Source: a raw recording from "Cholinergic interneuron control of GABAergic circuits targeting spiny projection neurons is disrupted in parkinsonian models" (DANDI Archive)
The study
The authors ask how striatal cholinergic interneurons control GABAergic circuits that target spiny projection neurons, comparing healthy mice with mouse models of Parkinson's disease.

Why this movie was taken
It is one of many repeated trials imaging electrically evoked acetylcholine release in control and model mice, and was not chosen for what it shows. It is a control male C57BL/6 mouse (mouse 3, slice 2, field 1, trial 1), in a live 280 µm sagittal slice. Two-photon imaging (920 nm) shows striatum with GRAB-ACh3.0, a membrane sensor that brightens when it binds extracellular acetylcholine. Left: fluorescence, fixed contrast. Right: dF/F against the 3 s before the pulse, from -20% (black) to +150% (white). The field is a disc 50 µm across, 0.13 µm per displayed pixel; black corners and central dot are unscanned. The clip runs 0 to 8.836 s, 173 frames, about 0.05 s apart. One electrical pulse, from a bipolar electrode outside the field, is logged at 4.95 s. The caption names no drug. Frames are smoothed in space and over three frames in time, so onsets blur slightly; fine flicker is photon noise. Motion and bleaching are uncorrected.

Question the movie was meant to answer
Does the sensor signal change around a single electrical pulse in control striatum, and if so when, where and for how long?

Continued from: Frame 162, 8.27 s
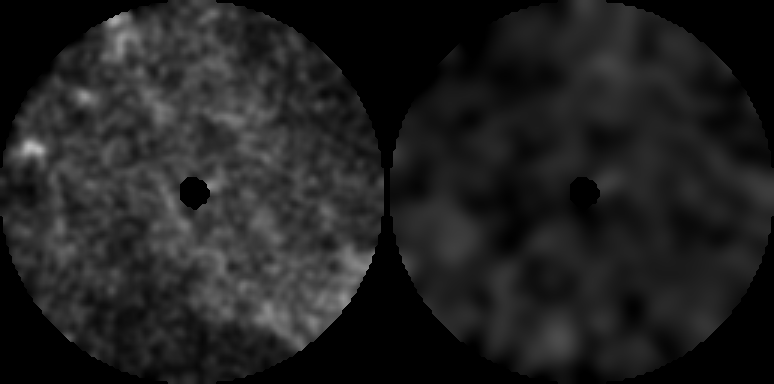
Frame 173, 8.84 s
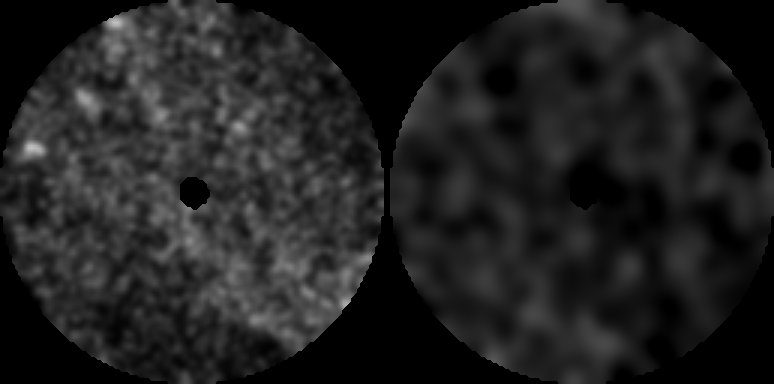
The striatal neuropil ends the recording at rest, 3.9 s after the pulse, with no late acetylcholine release. GRAB-ACh3.0 averages within 1% of its pre-pulse level. A weak rim patch at 8.48-8.53 s is gone by 8.63 s. It lies where a similar flicker appeared at 6.4 s, but this dim stretch fluctuated about as much before the pulse, so I would not call it release. The dips at 8.84 s, including one beside the centre, do not show a cholinergic pause: the last frame has no following frame to smooth with, so its noise is larger.

Over the whole trial, this single pulse was followed by one transient across nearly all the sampled neuropil. It peaked within about 0.1 s, roughly halved over the next 0.16-0.2 s, fell to about a tenth by 0.65 s, and left a faint tail that ended about 1.5-1.7 s after the pulse. That fits a synchronous volley in dense cholinergic axons, then diffusion, acetylcholinesterase breakdown and sensor unbinding. Without blockers, the movie cannot say whether those axons were excited directly or also through other inputs, nor show how GABAergic interneurons or projection neurons responded.

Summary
Striatal cholinergic interneurons send dense axons through neuropil containing GABAergic interneurons and projection-neuron dendrites. Acetylcholine released there can act on nicotinic and muscarinic receptors until it diffuses away and acetylcholinesterase breaks it down. GRAB-ACh3.0 reports sensor-bound acetylcholine, so its decay combines clearance with unbinding.

From 0 to 4.83 s, the axons produced no resolvable synchronous release; the field only dimmed by a few percent, probably from bleaching. Around the pulse logged at 4.95 s, the sensor rose across the centre (4.88 s) and then the rim (4.93-4.98 s), a lag probably set by scan order. The centre peaked near +115% dF/F at 4.98 s; the rim averaged about +95% a frame later, with a few stretches at the display limit. The signal roughly halved by 5.14-5.19 s and was a sixth of its peak by 5.45 s. A faint field-wide tail, about +10% at 5.60 s and +6% at 6.01 s, ended near 6.5-6.7 s. No second field-wide release followed through 8.84 s. This fits one synchronous volley followed by rapid and then slower loss of the signal, although the excitation route and downstream GABAergic response were not measured.

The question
Yes: the sensor signal rises around the pulse. Temporal smoothing accounts for the apparent lead at 4.88 s. The response covers nearly all the sampled neuropil. It is relatively weak in the sensor-poor region and at the brightest resting spots, which gain less light than their surroundings and so are probably not simply rich in working sensor. It peaks at 4.98-5.03 s, halves in about 0.16 s at the centre, and is about a tenth of its peak by 0.65 s, with a weak tail to about 1.5-1.7 s. Frames at 4.88-5.03 s show the rise, and those at 5.09-6.6 s the decay; earlier and later frames show rest.

The movie clearly answers whether, and roughly when and for how long, for this trial. It answers where only partly, because scan order, dim edges and display clipping affect the map. One trial cannot establish reproducibility or what control striatum does generally.

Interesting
1. The neuropil bordering the sensor-poor region is among the strongest responders, and gains about twice the field's average rise in absolute brightness, so a dim baseline is not the explanation. Cholinergic varicosities, or sensor membrane, may cluster beside a soma or bundle. Confidence in the bright border is high, but low in the cause. Repeated trials, a saturating agonist to map sensor capacity, and ChAT or VAChT staining of the same field would test it.

2. After the fast decay a small field-wide signal lingers to about 6.5 s, largest in one rim stretch that had lagged since 5.24 s. It follows where the evoked response was, and the brightest, weakly responding spots lack it, so it is probably bound sensor. Another field of the same slice showed much less tail at this time. Low-level acetylcholine dispersing from many sites, a little renewed firing, or slow unbinding could each cause it. Confidence is high in the tail, moderate in the slow rim stretch, and low in the cause. Motion-corrected repeats with an acetylcholinesterase inhibitor, which prolongs this sensor's evoked signal in other striatal slices (PMC13449880), and a receptor antagonist applied just after the volley would help.

3. Acetylcholine shows no resolvable undershoot after the tail. Cholinergic firing may not pause, or tonic acetylcholine may bind too little sensor for a pause to show; a brief pause could also be hidden under the tail. Confidence is moderate that no large dip occurred, low about why. Recording interneuron firing during imaging, and measuring the baseline drop with a muscarinic antagonist that blocks this sensor, would separate these.

